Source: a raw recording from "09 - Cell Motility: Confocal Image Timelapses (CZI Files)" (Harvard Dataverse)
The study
Cells in hydrogels were imaged hourly by confocal z-stack so that their movement could be tracked. There are three conditions, Control, Stiff and CondMed (inferred: untreated, stiffened gel, conditioned medium), each with three gels and three fields per gel, in four sessions. Species, cell type and gel composition are not stated; 3D culture is inferred.

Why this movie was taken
It is one routine recording of that set, not chosen for any event: Control, gel 2, field 2, 15-24 h session. Both panels show the same 639 µm field (10x/0.30, 1.07 µm per pixel). Left, grey: constitutive red fluorescent reporter, maximum projection of 27 planes (nominal step 5.67 µm). Right: the same signal in red over brightfield (middle plane only), used by the authors to track gel drift. Ten frames, 1 h apart, span 9 h; what hour 0 marks is unknown. Fluorescence is smoothed and its brightest parts saturate. Drift is uncorrected, so motion shared by the whole field is gel or stage drift. Depth movement is lost in the projection, and cells may brighten or fade by entering or leaving the imaged depth. Lack of red does not mean lack of reporter. Large round brightfield outlines are unidentified.

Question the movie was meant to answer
Do individual cells change position or shape over these hours, beyond any drift of the whole field?

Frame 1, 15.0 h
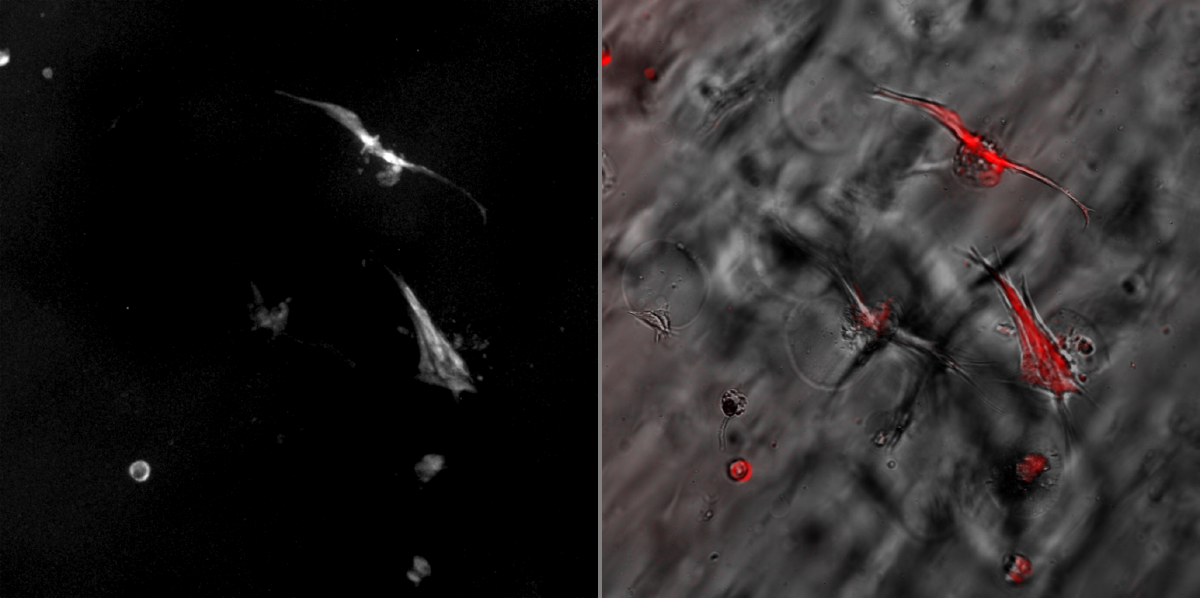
The system is a sparse population of reporter-expressing cells, apparently embedded in an untreated hydrogel. In other 3D cultures, mesenchymal-like cells push out actin-driven protrusions, grip the matrix through integrins and pull with actomyosin. To advance, they must also squeeze through the gel, remodel it or degrade it. The hourly stacks test whether these cells actually relocate or only remodel their arms in place, once drift shared by the whole field is discounted.

At 15 h the cells are already in different states. The uppermost cell is strongly polarised, with two thin opposing processes spanning roughly 270 µm tip to tip, so it has probably been spreading for hours. Its lower arm already ends in a fork, with a downward branch about 25 µm long and a shorter sideways one. Its neighbour below is a wedge, with a broad, pointed base tapering to a narrow, split end; which end would lead is unknown. The central cell shows little reporter, yet brightfield reveals long branching processes around it, though some may belong to other cells. Other cells remain compact, including one round cell about 23 µm across with a bright rim, which could be unspread, rounded up or dying. Several cells sit against or within large round outlines, possibly gel cavities or inclusions. The spread shapes imply adhesion and traction, but one frame cannot show migration.

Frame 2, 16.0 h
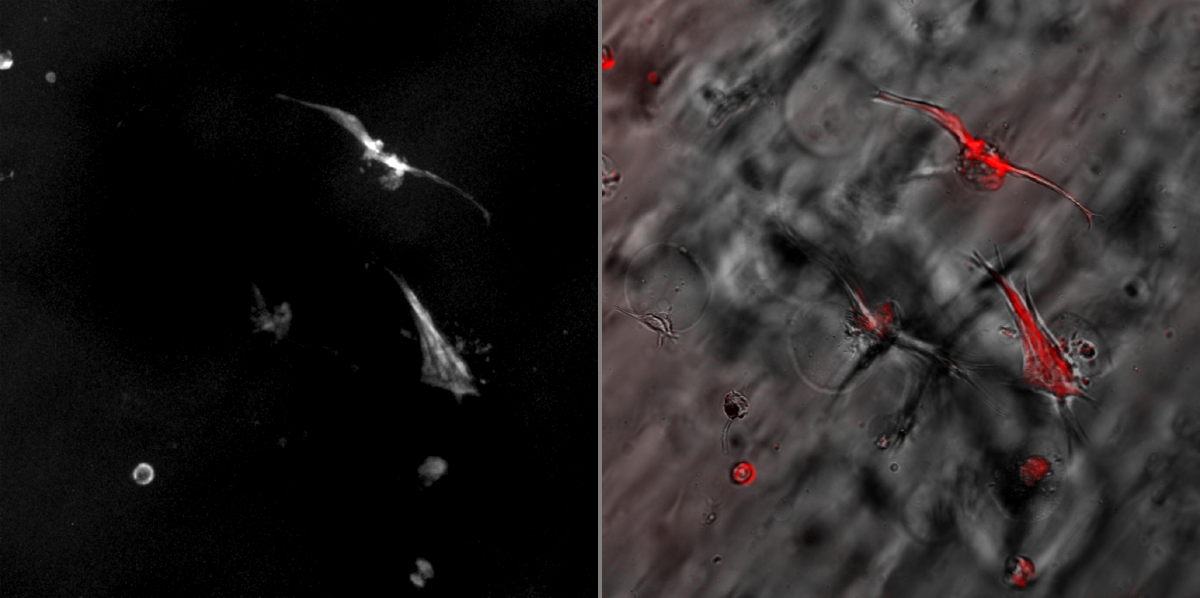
Over this hour the cells hold their ground and adjust only their edges. Compact cells, spread cells and gel features all shift together by about 4-5 µm, so the gel or stage probably moved and no cell has clearly migrated. The uppermost cell keeps both long processes at nearly the same span, and the wedge keeps its polarity. Stable shapes like these would fit arms anchored in the gel with traction balanced between their ends, so that neither end lets go, though forces are not measured here.

The local changes are at fine tips. At the wedge's broad base, fine processes that lay close together at 15 h now diverge as a fork, one of them displaced by several micrometres beyond the drift. At the forked end of the uppermost cell's lower arm, the sideways branch reaches about 5 µm farther while the downward branch ends about 5 µm shorter. The cells may be re-aiming protrusions, perhaps through actin-driven extension or sideways swinging, but a small focus change in this single brightfield plane could also reveal or hide thin branches. The wedge's base itself has not clearly advanced, so this could be probing rather than locomotion.

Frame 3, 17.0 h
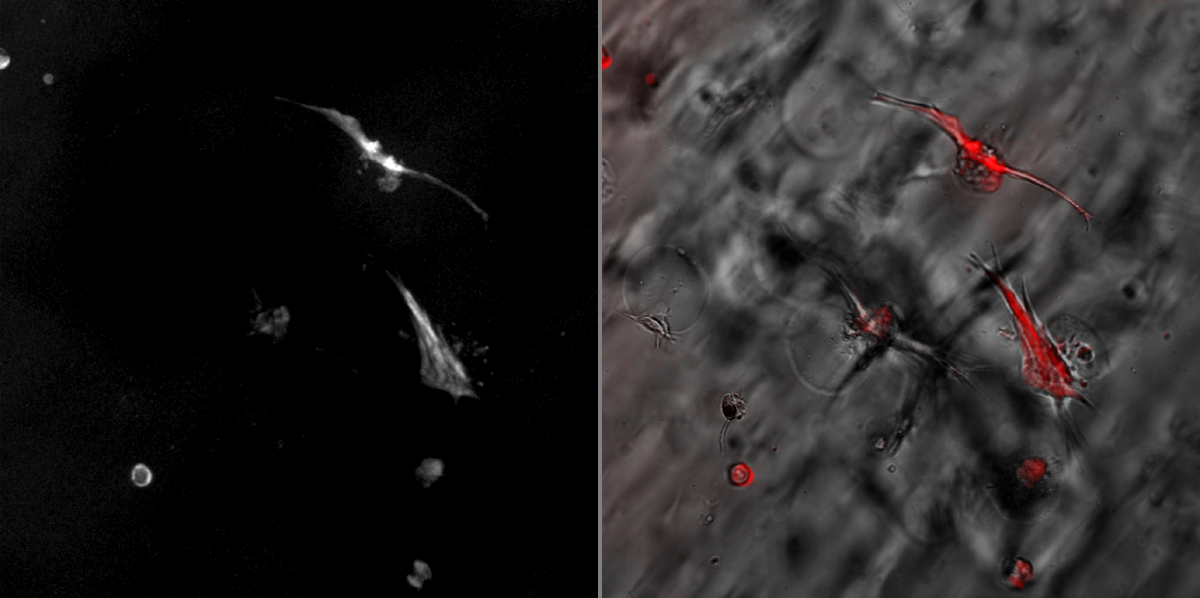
The cells again hold their positions. The round cell, both spread cells and the gel outlines move together by only about 2-3 µm, consistent with continued gel or stage drift. The uppermost cell keeps both long arms, and the wedge keeps its broad base and split narrow end. Neither end of the wedge retracts or clearly advances, as would be expected in a crawling cell. The fine processes at its base do not pull the body forward, which supports probing or anchoring over net movement so far.

At the tip of the uppermost cell's lower arm, the sideways branch now ends roughly 10 µm shorter while the downward branch keeps its length. One branch of a fork can be given up without slackening the arm, although a slight focus change could hide so thin a tip.

The central cell's upper process loses reporter signal while its brightfield outline persists, so the fading is not evidence of retraction. Background signal falls over the same hour here and in other control fields of the session, which points to a shared imaging change rather than to the cells.

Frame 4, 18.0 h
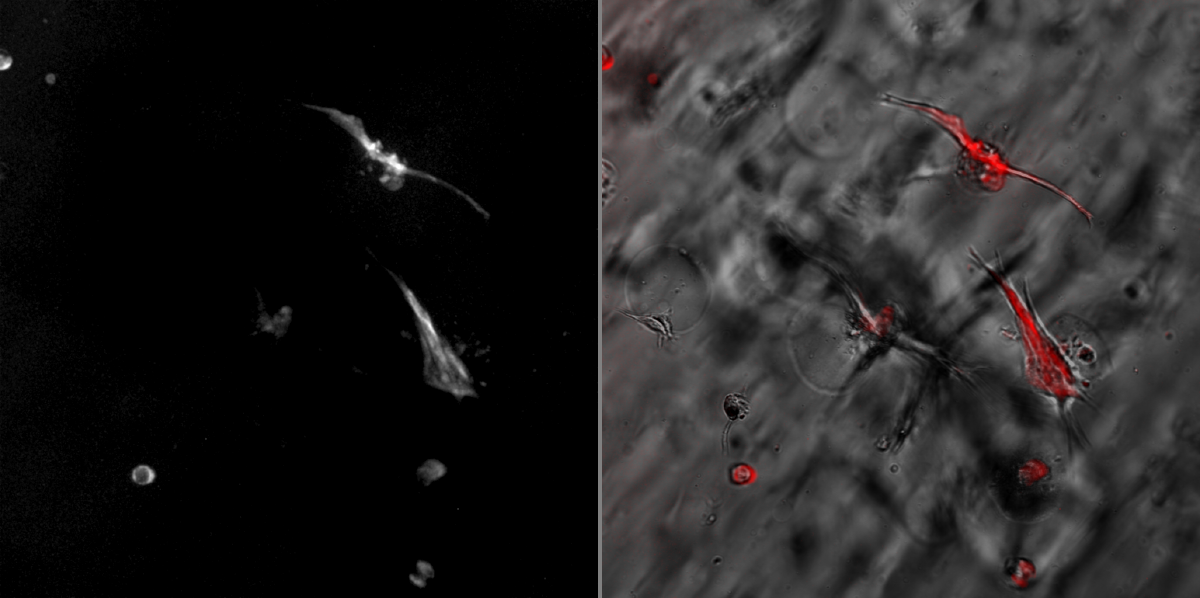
Two cells alter a tip while their bodies stay put. The wedge pushes its main narrow prong roughly 10 µm farther, seen both in brightfield and as a faint reporter streak in the projection through depth, while the neighbouring prong shortens and fades. That combination favours actin-driven extension of one prong as its neighbour is given up, over a simple change of focus. Its broad base holds.

The uppermost cell's upper arm reaches less far: its brightfield tip lies roughly 7-8 µm nearer the body, beyond the 2-3 µm of shared drift. The reporter-filled part ends more than 20 µm nearer, but a faint speck persists beyond it and signal falls across the field, so most of that loss is thin cytoplasm dropping below detection rather than the arm pulling back. The body does not follow, so a small release or sag of the tip is possible, and a tilt out of the brightfield plane would look similar. The opposite arm keeps its length in brightfield, with only a faint trace of reporter left in its downward branch.

No cell clearly relocates.

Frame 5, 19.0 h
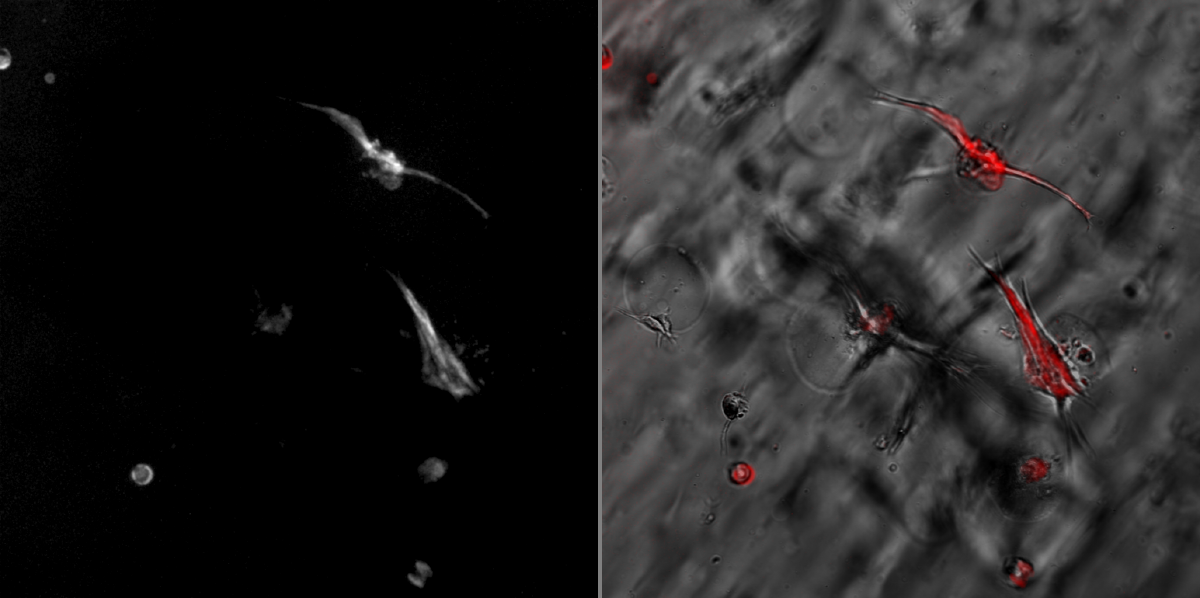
The cells again change only at their edges. The uppermost cell's upper arm ends about 5 µm farther out in brightfield, and its continuous reporter only about 4 µm farther, with faint specks still marking the thin stretch beyond. The shortening at 18 h was therefore not the start of lasting withdrawal. Small adjustment of a weakly held tip would fit, but so would a slight tilt, because the brightfield tip is faint.

The wedge begins to reshape one corner of its base. The reporter-filled sheet there narrows, and a separate thin finger along the flank now reaches slightly past it, as if cytoplasm were drawing out of the sheet and leaving a fine process. At the opposite end, reporter disappears from the narrow tip while the main brightfield prong ends almost where it did; the shorter neighbouring prong is no longer seen. Signal is still falling across the whole field, so the lost reporter says little about whether the prong let go.

The compact cell below the wedge shifts its reporter by about 2-3 µm beyond the 1-2 µm of shared drift, too little to call migration. No cell body clearly relocates; arms adjust around anchored bodies.

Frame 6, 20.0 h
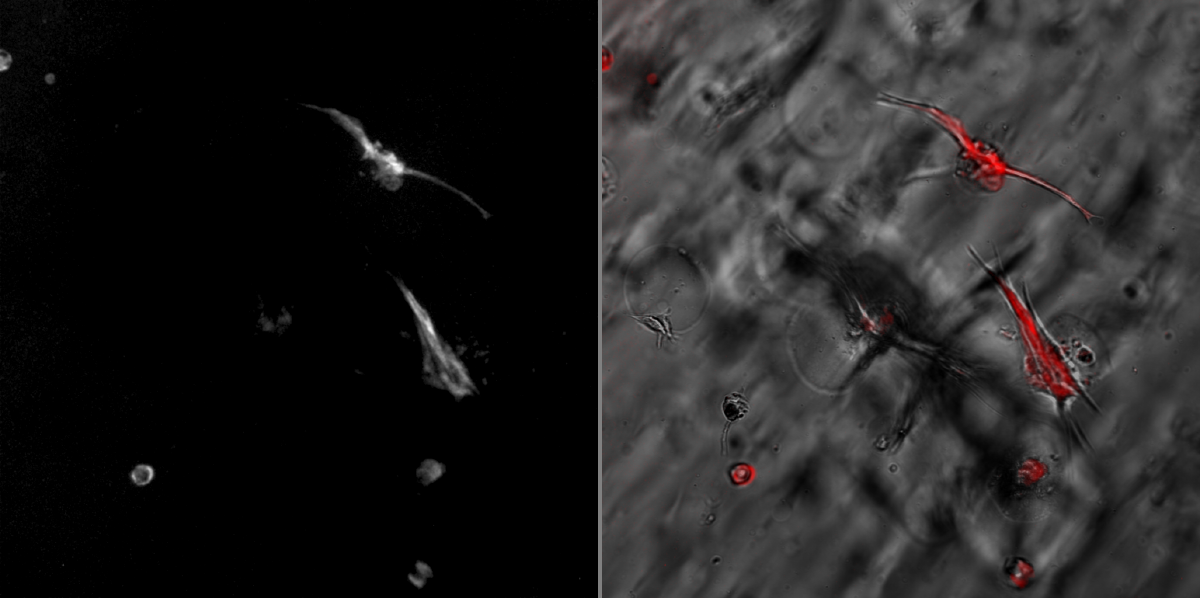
The spread cells shift emphasis between fine branches while their bodies stay put. At the forked tip of the uppermost cell's lower arm, the downward branch shortens by about 7 µm in brightfield as the sideways branch reaches about 7 µm farther, although shared drift is only about 1 µm. Competing protrusions that attach and let go separately would do this without moving the body; a change of focus remains possible. The upper arm barely changes: its reporter ends where it did and its brightfield tip lies no more than a few micrometres nearer the body.

The wedge's side prong beside the narrow tip appears roughly 10 µm longer, and a straight dark process now runs well past one corner of its base. Both suggest probing, or thin arms coming into the single brightfield plane. The main narrow tip and most of the base are unchanged.

The central cell's reporter dims into two patches as its brightfield processes persist, so the arms have not collapsed; signal is at its lowest across the field.

The compact cell below the wedge shifts its reporter back by about 3 µm, undoing a similar displacement an hour before. This could be slight rocking or reshaping, but is too small to call migration.

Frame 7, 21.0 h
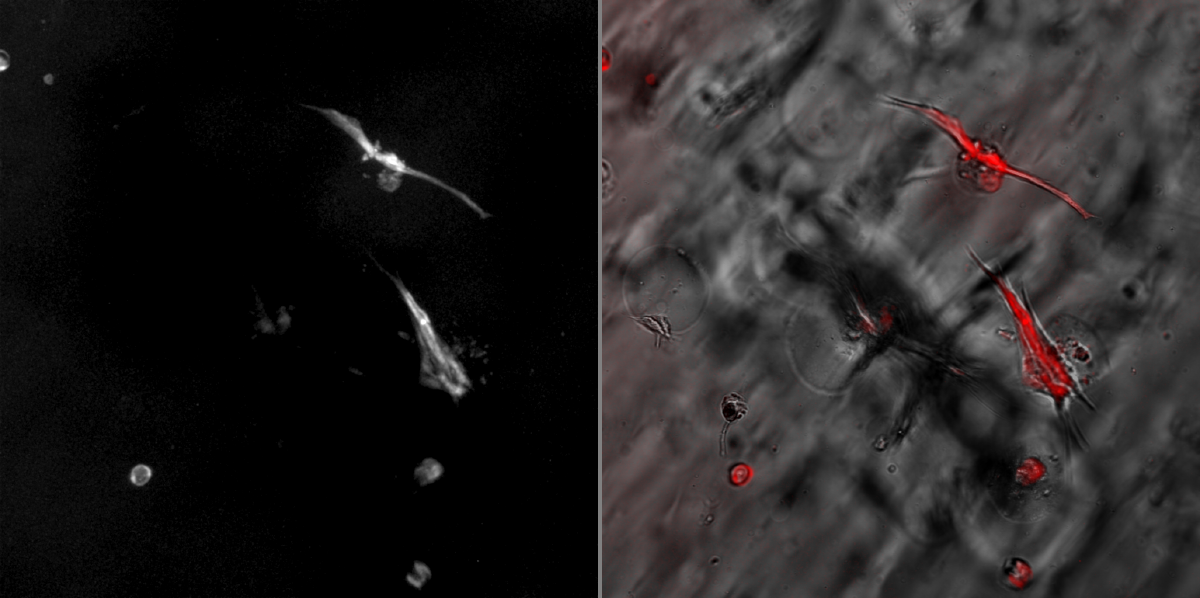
Two spread cells draw in local edges while their bodies stay put; shared drift is only about 1-2 µm. The downward branch of the uppermost cell's lower arm has disappeared from both brightfield and the reporter projection, even though signal is recovering elsewhere, while the sideways branch remains. Loss in the projection argues against simple defocus and suggests that this branch let go and was pulled back. The upper arm pauses, its reporter-filled tip ending almost where it did at 20 h.

The wedge draws reporter-filled cytoplasm in from one corner of its base by roughly 8 µm, although a thin dark process still runs beyond it. This fits a sheet collapsing onto a retraction fibre, with actomyosin pull a likely but unseen cause. Its side prong shortens or fades from the brightfield plane, where the uppermost cell's upper tip also blurs, so focus may explain that loss.

Beside the uppermost cell's body, reporter gathers into a small bright knob where there had been a web. The rounded lobe beneath the bright axis also stands out more sharply as reporter between them clears; it could be a bulging cell body or a second, compact cell. The compact cell below the wedge holds its place and shape. Reporter brightens in several cells, but background rises too, so increased expression is not shown.

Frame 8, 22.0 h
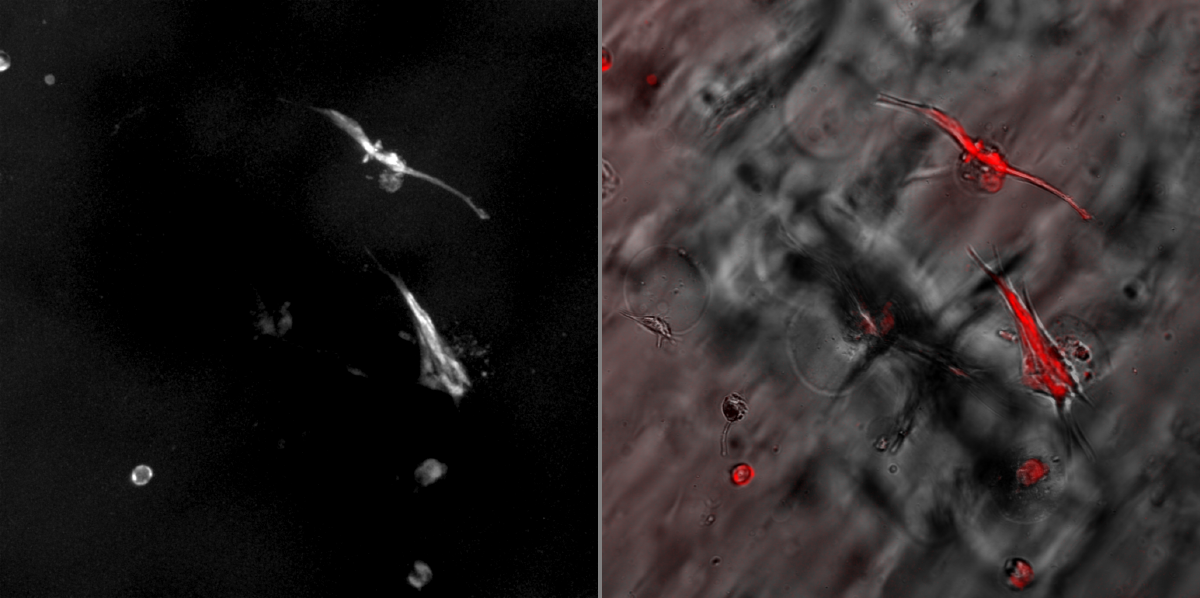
The cells keep trading fine processes while their bodies stay in place. The uppermost cell's lower arm is now blunt: its sideways branch ends about 8 µm shorter, and with the downward branch already gone, reporter fills a short stub. The wedge's side prong, which seemed to have retracted or faded at 21 h, reaches roughly 15 µm farther beside the main narrow tip. That tip and the body shift by no more than about 1-3 µm, close to the drift of roughly 1 µm. Actin protrusions that repeatedly extend without firm anchorage would behave this way, although the prong's return could also be tilt into focus.

A spread cell with little reporter, lying on the rim of a round outline at the far side of the field, loses a short knob-tipped prong that had pointed into the outline, and its edge there becomes smoother. The inclusions beside it stay sharp, which favours retraction over defocus.

The uppermost cell's upper arm is clearer in brightfield, while the bright reporter stops nearer the body and only a faint streak continues beyond. The distal arm is probably thin and holds little cytoplasm, so reporter length is again a poor guide to retraction. No cell clearly migrates.

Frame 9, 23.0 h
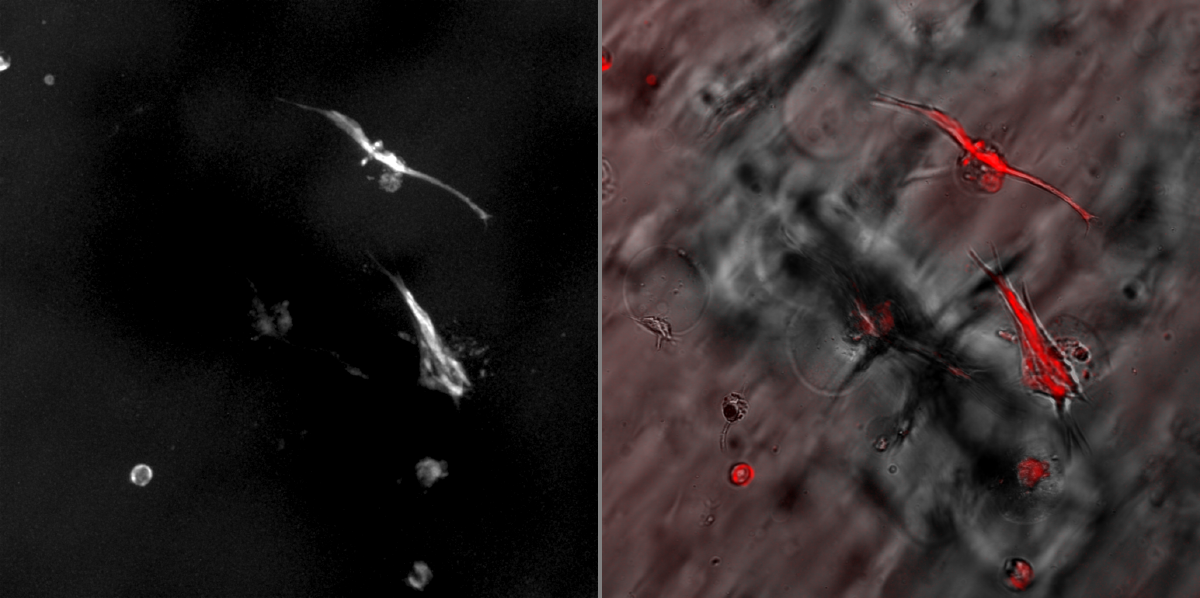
The spread cells keep working their ends while their bodies stay put; shared drift is under about 1 µm. The clearest change is in the uppermost cell's lower arm, whose blunt tip forks again. A downward branch about 20 µm long appears where the earlier one had been lost, and the sideways branch reaches about 5 µm farther. Reporter follows the downward branch for roughly 10 µm and brightfield shows it too, so this is probably regrowth by actin assembly, perhaps along the old track in the gel, although tilt into the brightfield plane could contribute. The upper arm's reporter again fills its thin end, while its brightfield tip gains only a few micrometres. That supports changing cytoplasmic content or brightness rather than real regrowth on that scale.

The wedge's side prong persists for a second hour, so it may have gained some anchorage. The compact cell below it turns knobbly in place, perhaps by blebbing or short protrusions.

The central cell's reporter brightens along its processes, but background rises with it, so new material there is not shown. No cell clearly migrates.

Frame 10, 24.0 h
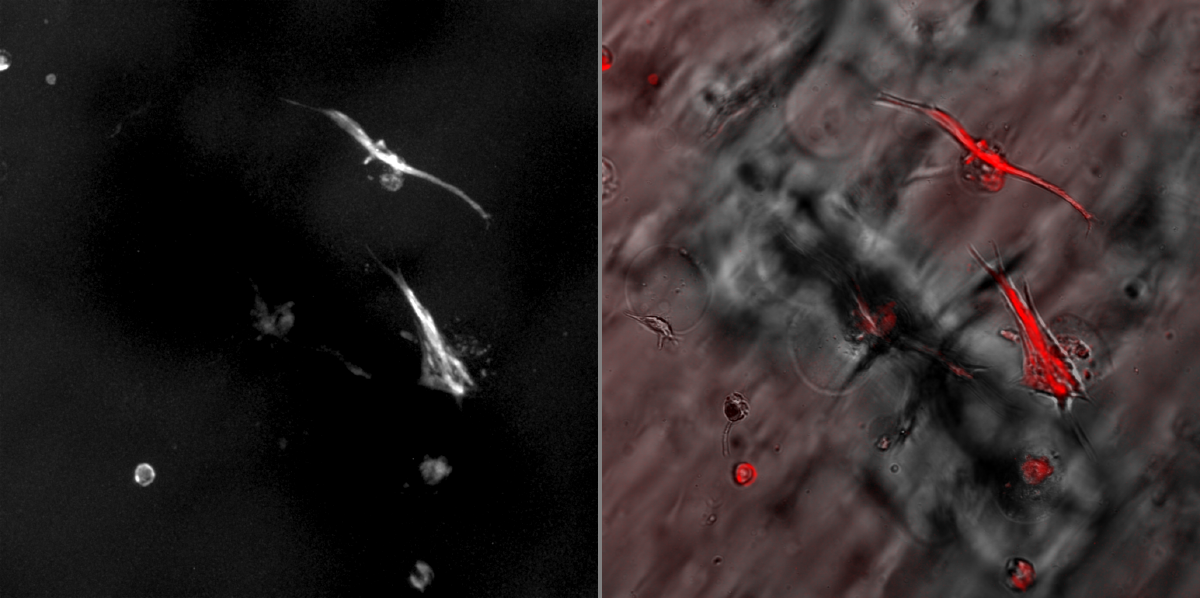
The cells finish the session still anchored, trading fine processes at their ends without carrying their bodies along. The uppermost cell keeps the downward branch of its lower fork for a second hour, at least as long as before in both brightfield and reporter, while the sideways branch swings toward it and makes the fork look narrower. The regrown branch may therefore have found some anchorage.

The wedge's main narrow tip reaches about 5-7 µm farther, back to about where it ended at 22 h, while its side prong hardly changes and its bright base shifts only with the 2-3 µm of shared drift. Below that base, the dark fan of processes thins to fewer strands, while a fine strand appears at one corner. The cell may be turning over actin-based protrusions at both ends, but changes in opposite directions also fit a slight tilt or refocus. The compact cell keeps its knobbly outline in place.

Across these nine hours the cells remodel their arms, but no cell body clearly relocates within the field. Balanced traction or a confining gel could explain this; movement in depth remains untested.

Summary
The spread cells behave like anchored cells. In other 3D cultures, actin pushes out thin processes, integrins grip the matrix and actomyosin pulls; dermal fibroblasts in synthetic gels carry vinculin-containing features at their protrusion tips (PMC3857815). A body stays put when these pulls balance or the gel confines it, though neither was measured here.

At 15 h the uppermost cell already spans about 270 µm between two arms, the wedge is polarised, and other cells are compact. These broad forms persist to 24 h, while the field drifts only about 6-7 µm in total. The activity is at the ends. The uppermost cell's lower arm starts forked, loses its downward branch by 21 h, is blunt at 22 h, and regrows that branch at 23-24 h. The wedge's main narrow prong extends about 10 µm at 18 h and largely stays out, while reporter-filled cytoplasm draws in from one corner of its base, most clearly at 21 h. A cell with little reporter loses a short prong at 22 h. The compact cell below the wedge becomes knobbly at 23-24 h. Signal falls to a minimum at 20 h and then rises in other control fields too, so brightness is a poor guide to shape.

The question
Partly answered. For position, 15 h against 24 h shows the uppermost cell, the wedge and the compact cells keeping their places to within about 2-3 µm once shared drift is allowed for, so none clearly migrates in the plane. Smaller shifts and movement in depth remain untested.

For shape, cells do change locally. The loss and regrowth of the lower arm's branch is the best case, being seen in brightfield and in the reporter projection; the wedge's prong at 18 h is also seen in both, and the withdrawal at its base corner is clear in reporter. The upper arm's apparent shortening at 18-22 h is mostly dim cytoplasm, since its brightfield tip stays within about 8 µm. The wedge's side prong changes length repeatedly, but only in single-plane brightfield, where focus could explain it. Hourly frames also miss faster cycles.

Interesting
1. A round, granular, reporter-containing lobe sits beneath the uppermost cell's axis from 15 to 24 h, and a small bright knob forms beside the body at 21 h and persists. The lobe could be that cell's bulging body or a second cell attached to it. I am confident that it persists, but not what it is. Nuclear and membrane labels, viewed through the stack, would tell.

2. Reporter-positive specks lie along the wedge's flank, near a vesicle-filled body inside a round outline. The largest vesicle shifts roughly 8-10 µm toward the wedge over the session, beyond drift, and another control field shows a similar granular cluster beside a spread cell. They could be fragments of a dying cell, shed cytoplasm or material being taken up. I am fairly sure the specks are real and unsure of their origin. Annexin V, a viability dye and higher-resolution imaging would separate these.

3. Compact cells stay unspread for nine hours beside elongated neighbours. They may lack adhesion, be locally confined, or be dying; the round cell's bright rim suits several of these. The persistence is clear, the cause a guess. Viability staining, integrin blocking and local gel-stiffness mapping, with longer tracking, would test it.

